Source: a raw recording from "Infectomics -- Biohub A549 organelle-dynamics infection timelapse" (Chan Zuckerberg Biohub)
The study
Live A549 human lung adenocarcinoma cells carrying fluorescent reporters are imaged in 3D over time on Mantis, a combined label-free and light-sheet microscope. With this marker the set has 45 fields with dengue virus (MOI 5; five wells) and 9 uninfected fields (one well). Fields of one well can overlap, so they are not independent replicates.

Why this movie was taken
It is one field of a collection following organelles during infection, not chosen for what it shows; it may be uneventful. Dengue virus, MOI 5. Left: fluorescence, green = SEC61B (endoplasmic reticulum), magenta = pAL40 (viral infection reporter). The record does not describe pAL40's design; from general knowledge, such sensors are anchored in the endoplasmic reticulum and move into the nucleus once cut by the viral protease. Right: label-free phase, same field, one plane. 67 frames, 30 min apart, 3 to 36 h after infection (taking the archive's 'hours post perturbation' as the first frame); 0.227 µm per pixel. Fluorescence is a projection that may not span the cells' whole depth, shown with fixed contrast and gamma 0.7; bright parts can saturate. No correction for bleaching, drift or focus.

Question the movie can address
Do the reporter's location, the endoplasmic reticulum signal and the cells' shape or number change over time, and if so when and in which cells?

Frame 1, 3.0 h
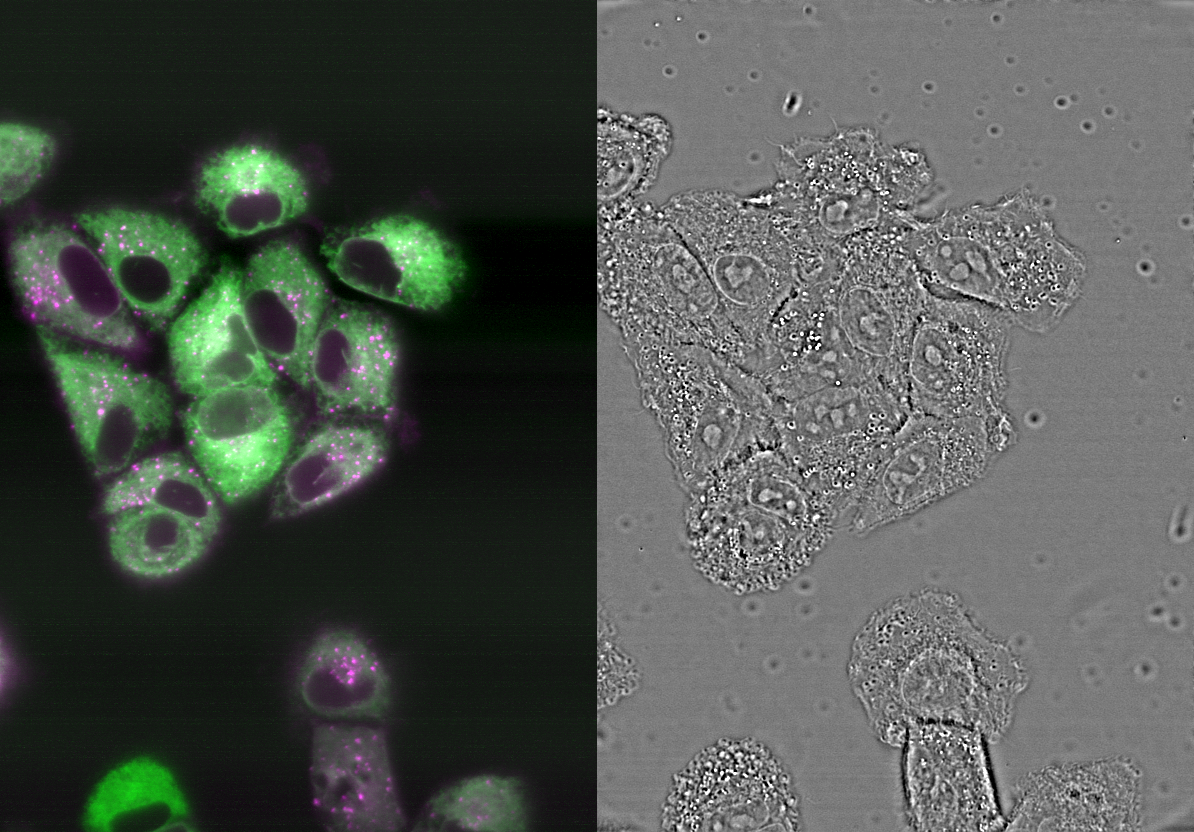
These A549 lung epithelial cells are at an early stage of a dengue challenge, and their endoplasmic reticulum (ER) still looks well organised. SEC61B, part of the translocon that passes new proteins into the ER, marks a dense network through the cytoplasm and the rim of each nuclear envelope, including inward folds in a few nuclei.

Dengue depends on this organelle. In other work, the virus enters by endocytosis, its RNA is translated at the ER into one polyprotein, the viral NS2B-NS3 protease helps cut it, and replication takes place in remodelled ER membrane. If pAL40 works as such sensors usually do, protease activity would release it into the nucleus; with one ER-anchored sensor in other human cells, that began about 8 h after dengue infection (PMC9640912).

That has not clearly happened here: pAL40 lies in a cytoplasmic haze and puncta, while most nuclei are dark with only a faint reporter signal. Uninfected cells of the same set have the same haze, puncta and dark nuclei, so the puncta, perhaps reporter aggregates or lysosomes, are not a product of the virus. Cells differ widely in both markers, probably from uneven expression, so each must be compared with itself over time.

Phase shows spread cells in a close island, with intact nuclei, distinct nucleoli and many cytoplasmic granules or droplets. A block-like cell below the island has no clear nucleus and may be in mitosis. At 3 h, even cells that took up virus may have made little protease, so this serves as an early reference.

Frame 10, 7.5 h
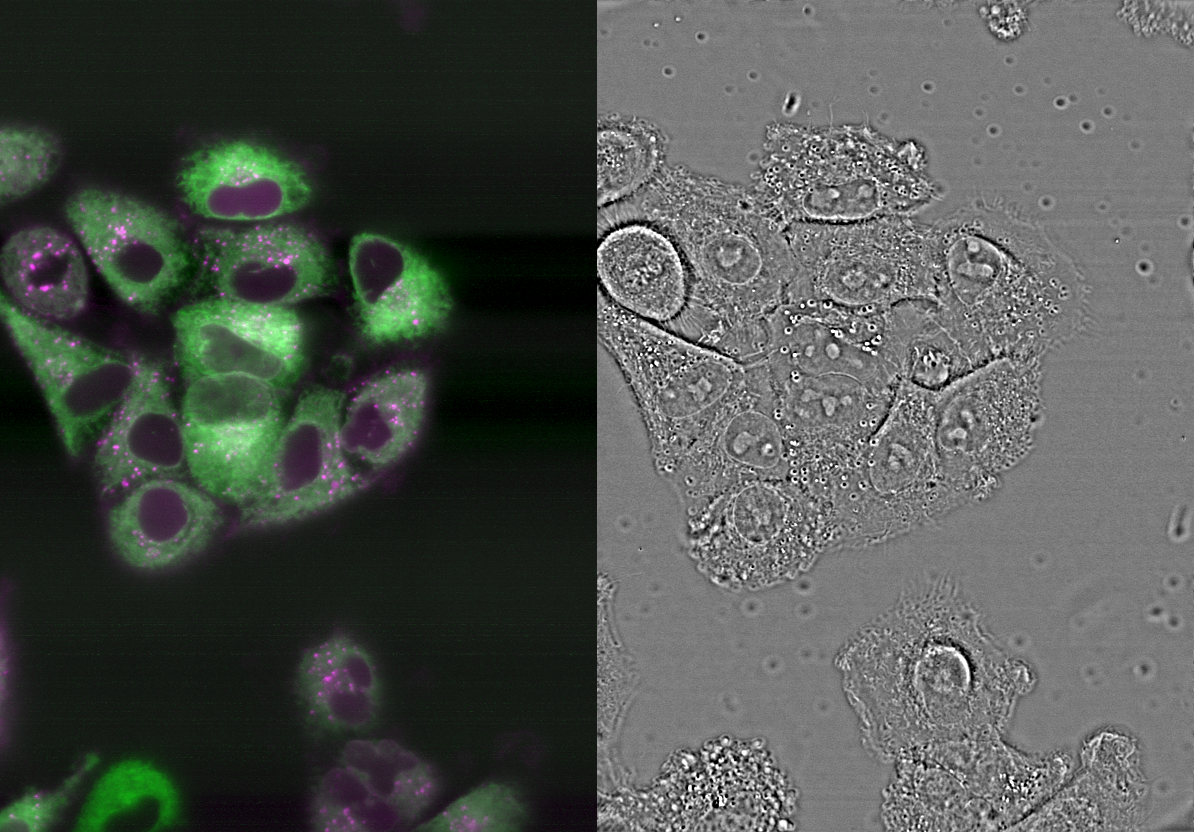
The infected monolayer is still behaving like a healthy, motile epithelium: cells crawl past one another, one divides and another is probably entering mitosis. Two right-flank neighbours trade places, one elongating and sliding toward the island's lower edge as the other moves inward. By 7.5 h the puncta-rich cell at the left margin has rounded up in phase, and its smooth nuclear outline has given way to an irregular zone that excludes both markers. This is probably mitotic entry, with condensed chromosomes excluding ER, rather than virus-induced death, though later frames must decide.

The block-like cell below the island was finishing mitosis: by 3.5 h it is two cells, and by 4 h both are flattening around lobed, SEC61B-rimmed nuclei that exclude pAL40. So nuclei rebuilt this early start dark, and lobing follows division in these cells before infection has had time to advance.

pAL40 rises modestly in the uppermost cell's nucleus from about 5 h, from roughly 0.4 of its cytoplasmic level at 3 h to about equal by 7 to 8 h. That could be early protease release, but its cytoplasmic puncta persist and the nucleus changes shape in the plane, so focus may contribute. SEC61B still marks an ordered ER in interphase cells.

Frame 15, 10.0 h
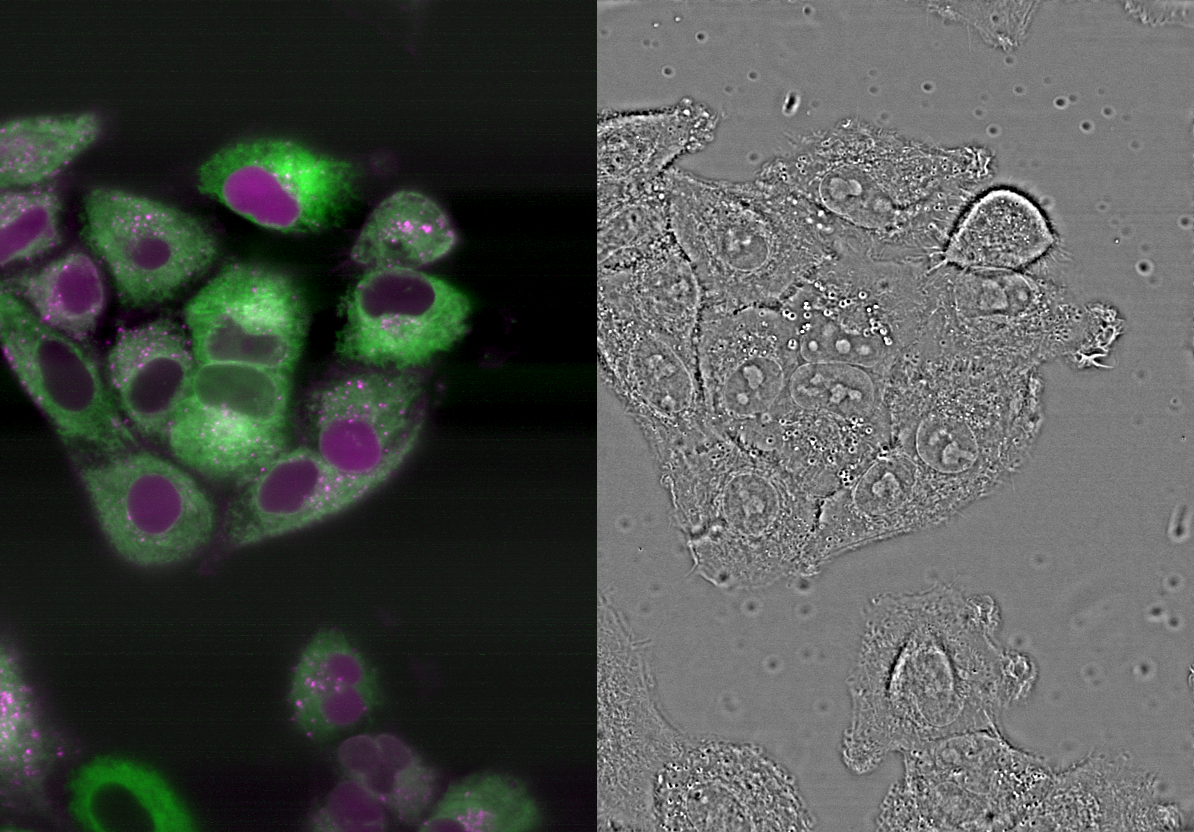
Viral protease is now probably active in a growing subset of cells. The uppermost cell's nucleus fills steadily with pAL40, from about its cytoplasmic level at 7.5 h to three times it at 10 h, while its cytoplasm pales: reporter is moving, not just being made. Weaker rises appear in the lower-right pair, the lowest island cell and the lobed-nucleus cell below. Meanwhile the two central cells and the SEC61B-rich right-flank cell keep low nuclear signal, so a field-wide background or focus shift is unlikely, and uninfected fields of the same set show no such rise. The timing also fits another ER-anchored sensor, released from about 8 h after dengue infection (PMC9640912). Puncta persist in several responding cells, so they are not simply the pool being released.

The rounded left-margin cell had divided by 8 h, confirming mitosis. Its daughters re-spread and slowly gain nuclear pAL40. Uninfected cells dividing in these hours re-form dark nuclei, so opening the nuclear envelope does not by itself load them, and cleavage probably explains this gain too. The puncta-rich cell below the uppermost one crawls to the right flank, then rounds and loses its clear nuclear outline at 10 h, probably entering mitosis too.

SEC61B shows no ER collapse: protease output seems to precede visible damage.

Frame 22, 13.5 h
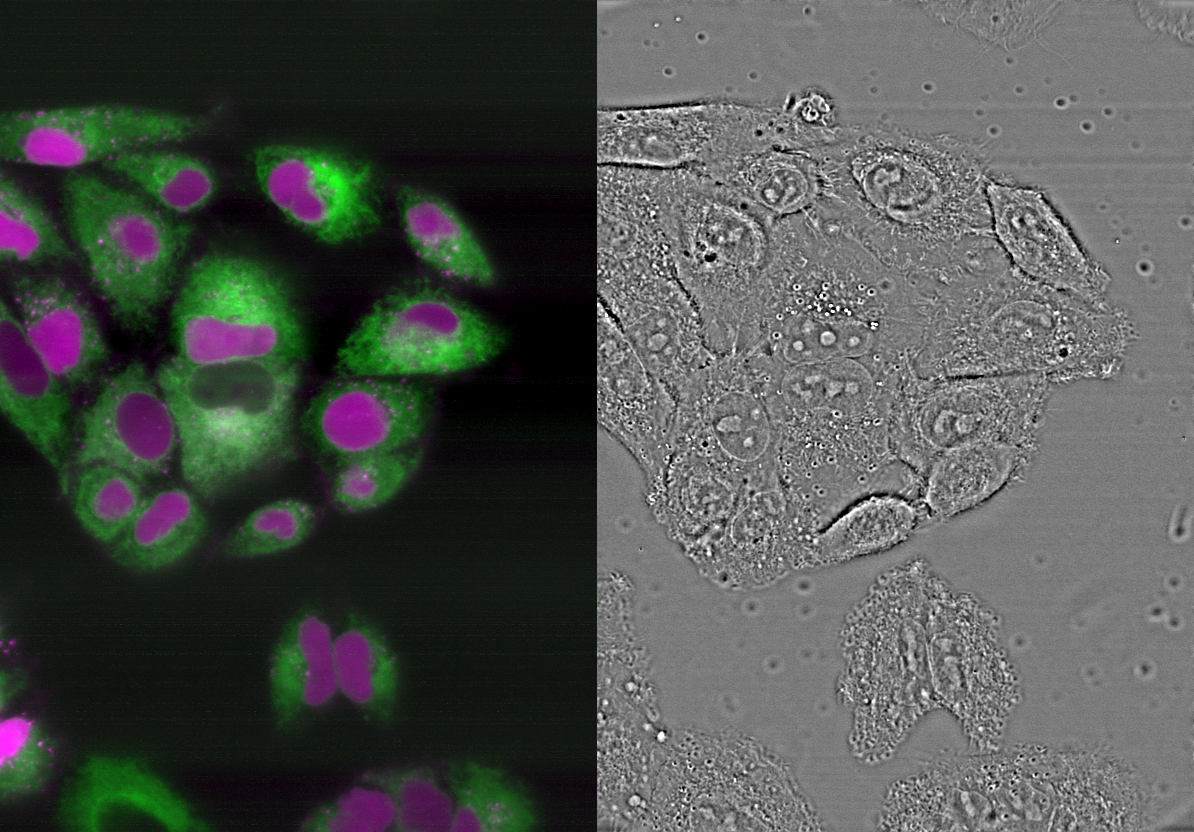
Nuclear import of pAL40 is spreading across the island while cells keep dividing, so probable protease activity has not yet stopped the cell cycle. The upper central cell is the best evidence: its nucleus holds less reporter than its cytoplasm at 10 h, twice as much by 12 h and about three to four times by 13.5 h, without rounding, so mitotic mixing cannot explain it. The lower central nucleus stays at about half its cytoplasmic level. Such unequal nuclei argue for two separate cells whose infections started or progressed differently. The upper cell of the lower-right pair also brightens without dividing, and its puncta thin out. They may contribute to the released pool, but puncta also thin slowly in uninfected fields, so turnover is an alternative.

The right-flank cell divides by 10.5 h, and one daughter crawls inward beneath the uppermost cell. The lobed-nucleus cell below the island rounds onto retraction fibres at 11.5 h, dispersing its reporter, and is two daughters by 12 h. The lowest island cell rounds by 12 h, and its daughters concentrate nuclear reporter again by 13.5 h. The lower member of the pair follows. SEC61B still shows no ER collapse.

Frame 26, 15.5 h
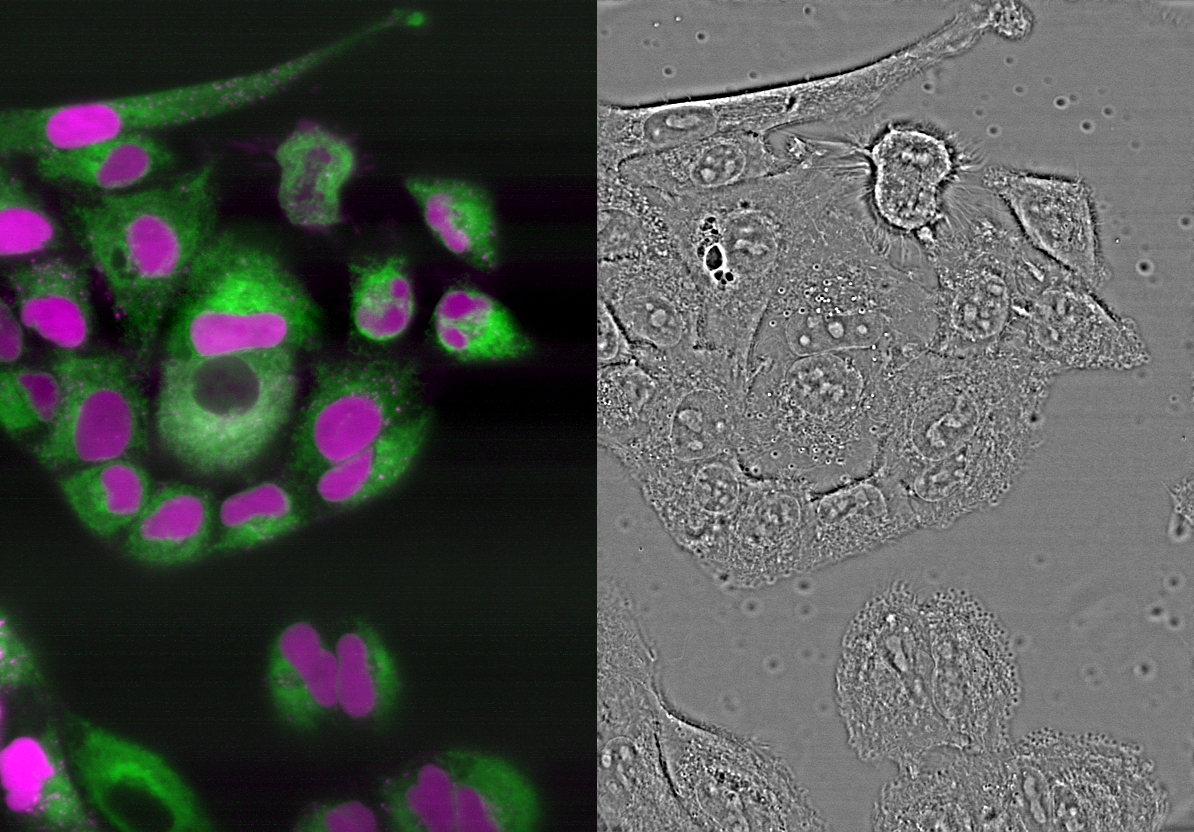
Infected cells keep dividing and crawling although pAL40 now sits in most nuclei. The right-flank cell, interphase at 14 h, forms a metaphase plate that excludes SEC61B by 14.5 h and is two daughters by 15 h. The stretched cell along the left margin also rounds at 14 h and is two cells by 14.5 h. Each right-flank daughter collects pAL40 in several separate compartments, suggesting lobed nuclei or micronuclei. Uninfected A549 cells of the same set, and the pair born here at 3.5 h, also have multilobed nuclei after division, so this needs no viral cause. The uppermost cell's nucleus is whole at 15 h, but by 15.5 h the cell is rounded, hourglass-shaped and held by retraction fibres, with reporter dispersed. This is probably rapid mitosis, though contraction before death is not excluded.

The lower central nucleus stays dark while its cytoplasm holds abundant pAL40, so it has reporter but has probably cleaved little. Near the upper-left interior nucleus, vacuole-like spaces excluding both markers enlarge beside dark phase inclusions, perhaps a swollen lysosome or engulfed debris; uninfected cells show similar dark inclusions. The reporter-rich cell along the upper margin sends out a long, ruffle-tipped process. Interphase ER remains largely ordered.

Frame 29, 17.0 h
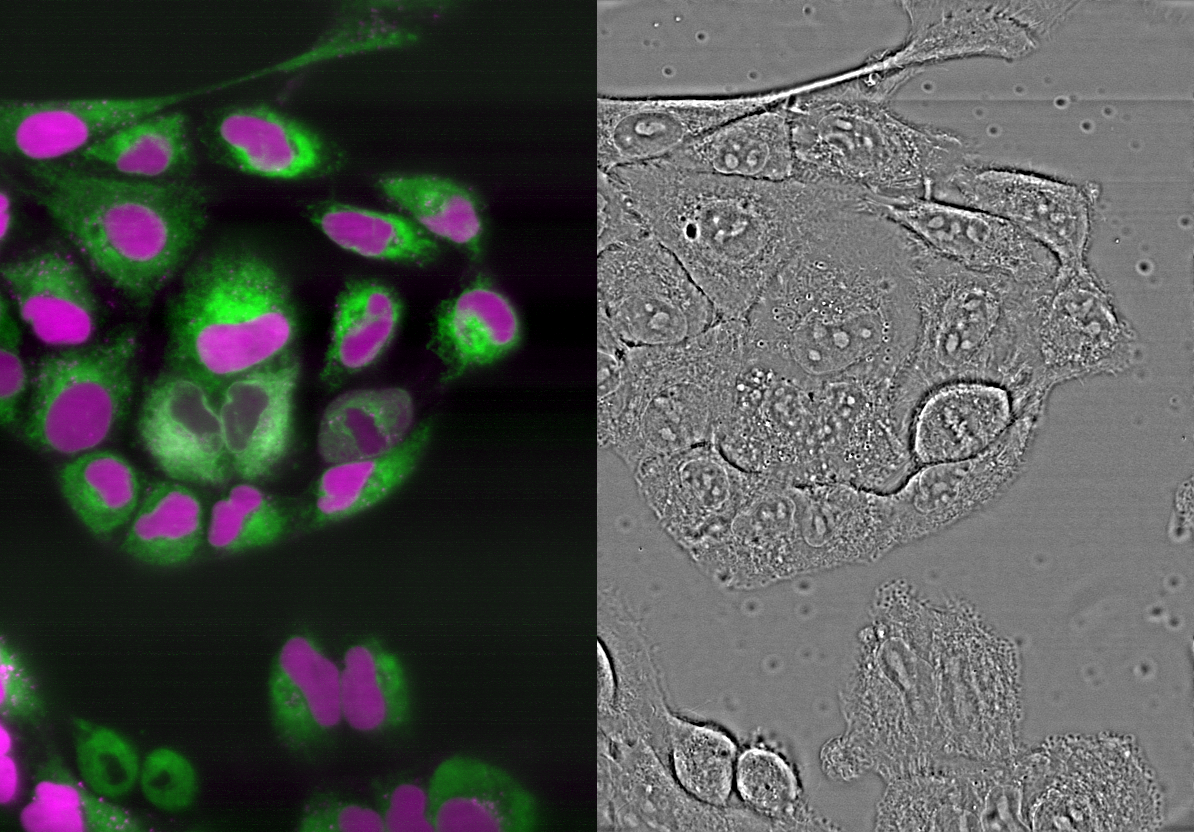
The lower central cell now provides an internal control for mitosis. Its dark nucleus loses its outline at 16 h as the cell rounds, two daughters stand apart by 16.5 h, and by 17 h both re-form SEC61B-rimmed nuclei that still hold only about 0.6 to 0.8 of the cytoplasmic pAL40. Here, opening the nuclear envelope did not by itself load the nucleus, probably because uncleaved reporter stays tied to ER membrane. Uninfected cells dividing over the same hours behave alike: their daughters' nuclei are dark too. Nuclear signal in other daughters of this field is therefore fair evidence of cleavage.

The uppermost cell produced two daughters by 16 h, both with nuclear pAL40, so its contraction was mitosis. The upper cell of the lower-right pair rounds at 17 h, with reporter dispersed but strongest in an ER-poor centre around probable chromosomes. The SEC61B-rich lower-left cell also divides, but its scant reporter makes its dark nuclei uninformative.

The right-flank daughters' nuclear compartments partly merge, favouring lobed nuclei over lasting micronuclei. The vacuole-like spaces and inclusions shrink, consistent with digestion or expulsion.

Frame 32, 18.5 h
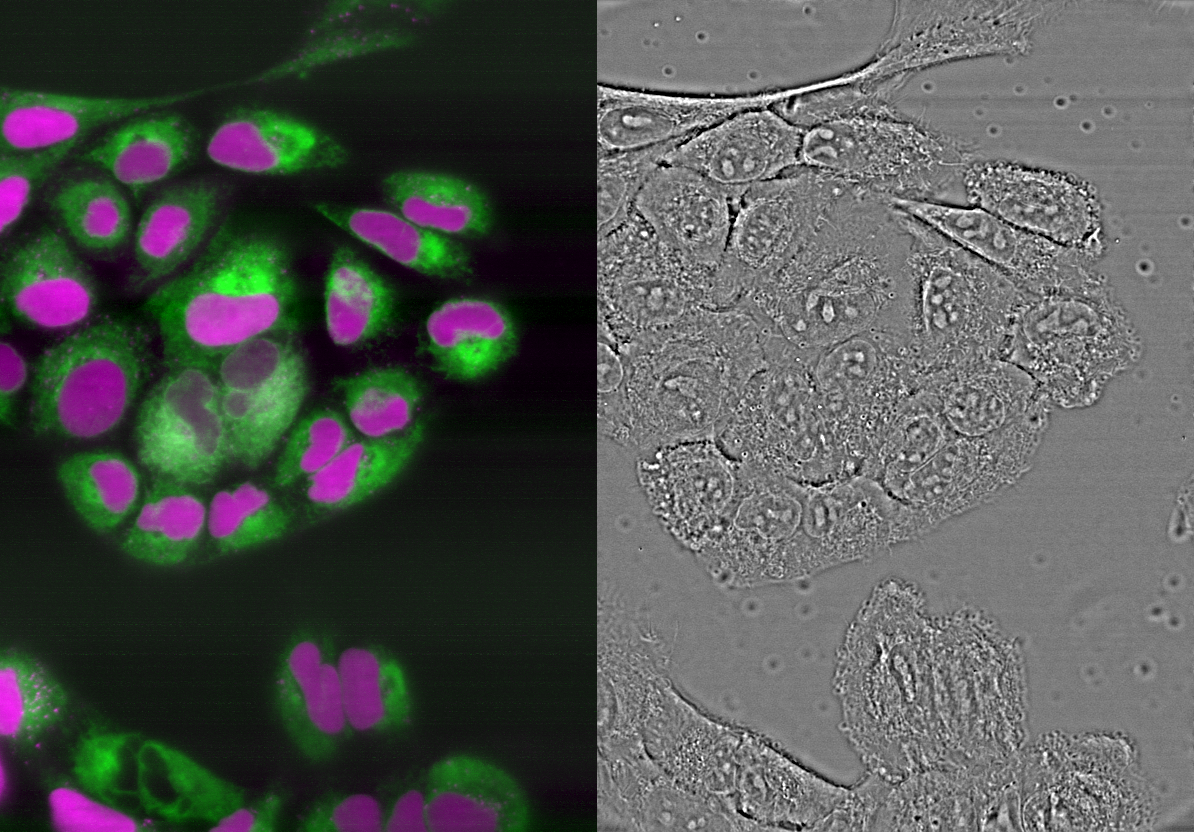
The reporter-positive cells still complete mitosis quickly, so probable protease activity is not yet blocking division. The upper-left interior cell has an intact nucleus at 17.5 h, is round with a central plate at 18 h, and by 18.5 h is two daughters whose nuclei have already collected pAL40. While its envelope is open, reporter spreads through the cell but is scarcer in the SEC61B-rich ring around the spindle region, as expected of a soluble, cleaved product. The dividing upper cell of the lower-right pair separates by 17.5 h, and its daughters also reload their nuclei.

The lower central daughters still hold less pAL40 in their nuclei than in their cytoplasm, about two hours after separating; any rise is slight. One has a small SEC61B-rimmed compartment beside its main nucleus, a possible micronucleus or lobe.

In the upper central cell, a dense SEC61B patch persists against its indented nucleus. Virus-remodelled ER could look like this, but so could ordinary perinuclear ER.

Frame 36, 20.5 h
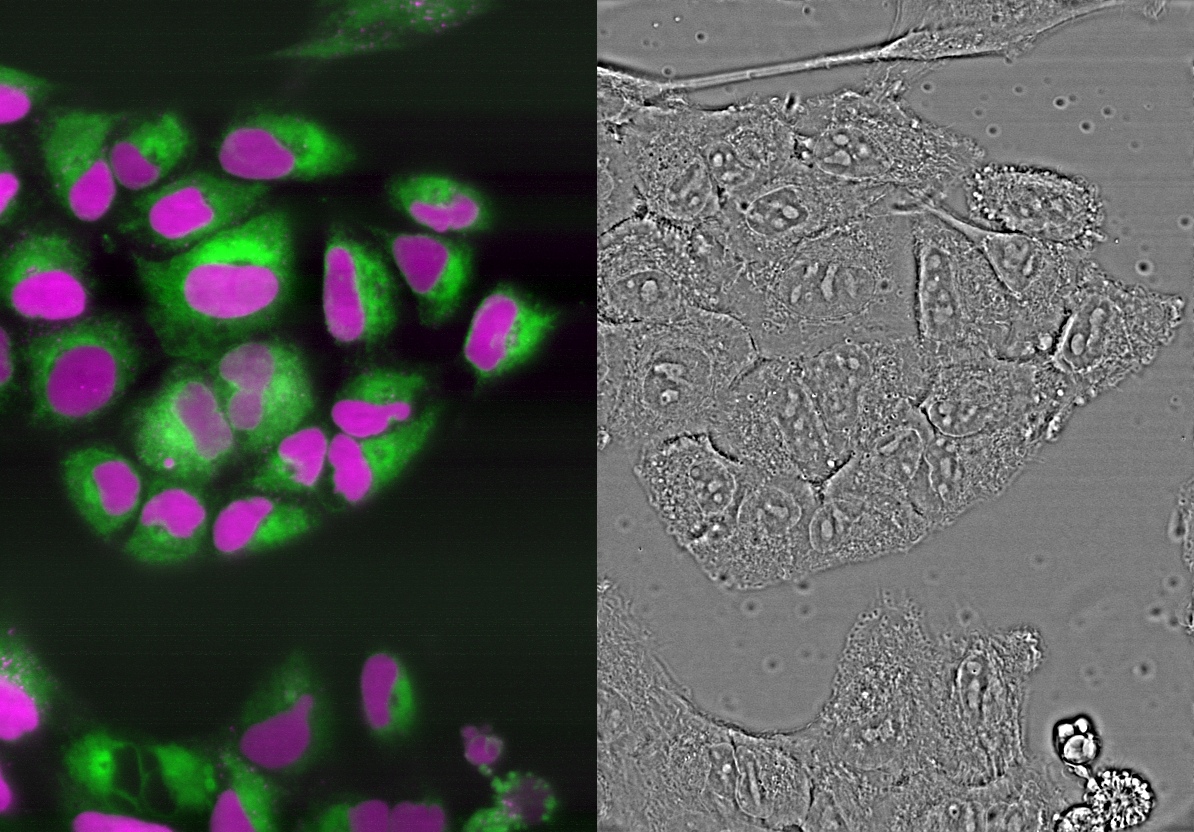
The infected population shows its first unmistakable cell death. At the lower-right edge, a cell that was spread, with pAL40 in its nucleus, at 19 h has become a blebbing, phase-bright mass by 19.5 h, and its remains break into separate clusters by 20.5 h. SEC61B lies mainly in one cluster and pAL40 in a body pulled away beside it. Such rapid shrinkage and fragmentation suggest apoptosis. Virus is a plausible trigger, but one death also fits background loss, and equally reporter-bright neighbours remain flat and intact.

The lower central daughters now load. Nuclear pAL40 passes the cytoplasmic level between 19 and 20 h and is about twice it by 20.5 h, four hours after separation and with envelopes closed, so cleavage and import are more likely than mitotic loading. The upper central cell took about as long to cross this range, between roughly 10.5 and 12 h, so these daughters are late rather than slow. The right daughter's side compartment joins its main nucleus by a neck, favouring a lobe over a micronucleus. The left daughter accumulates one pAL40-rich spot, perhaps an aggregate or micronucleus.

No island cell visibly rounds to divide; two hours is too short to infer arrest.

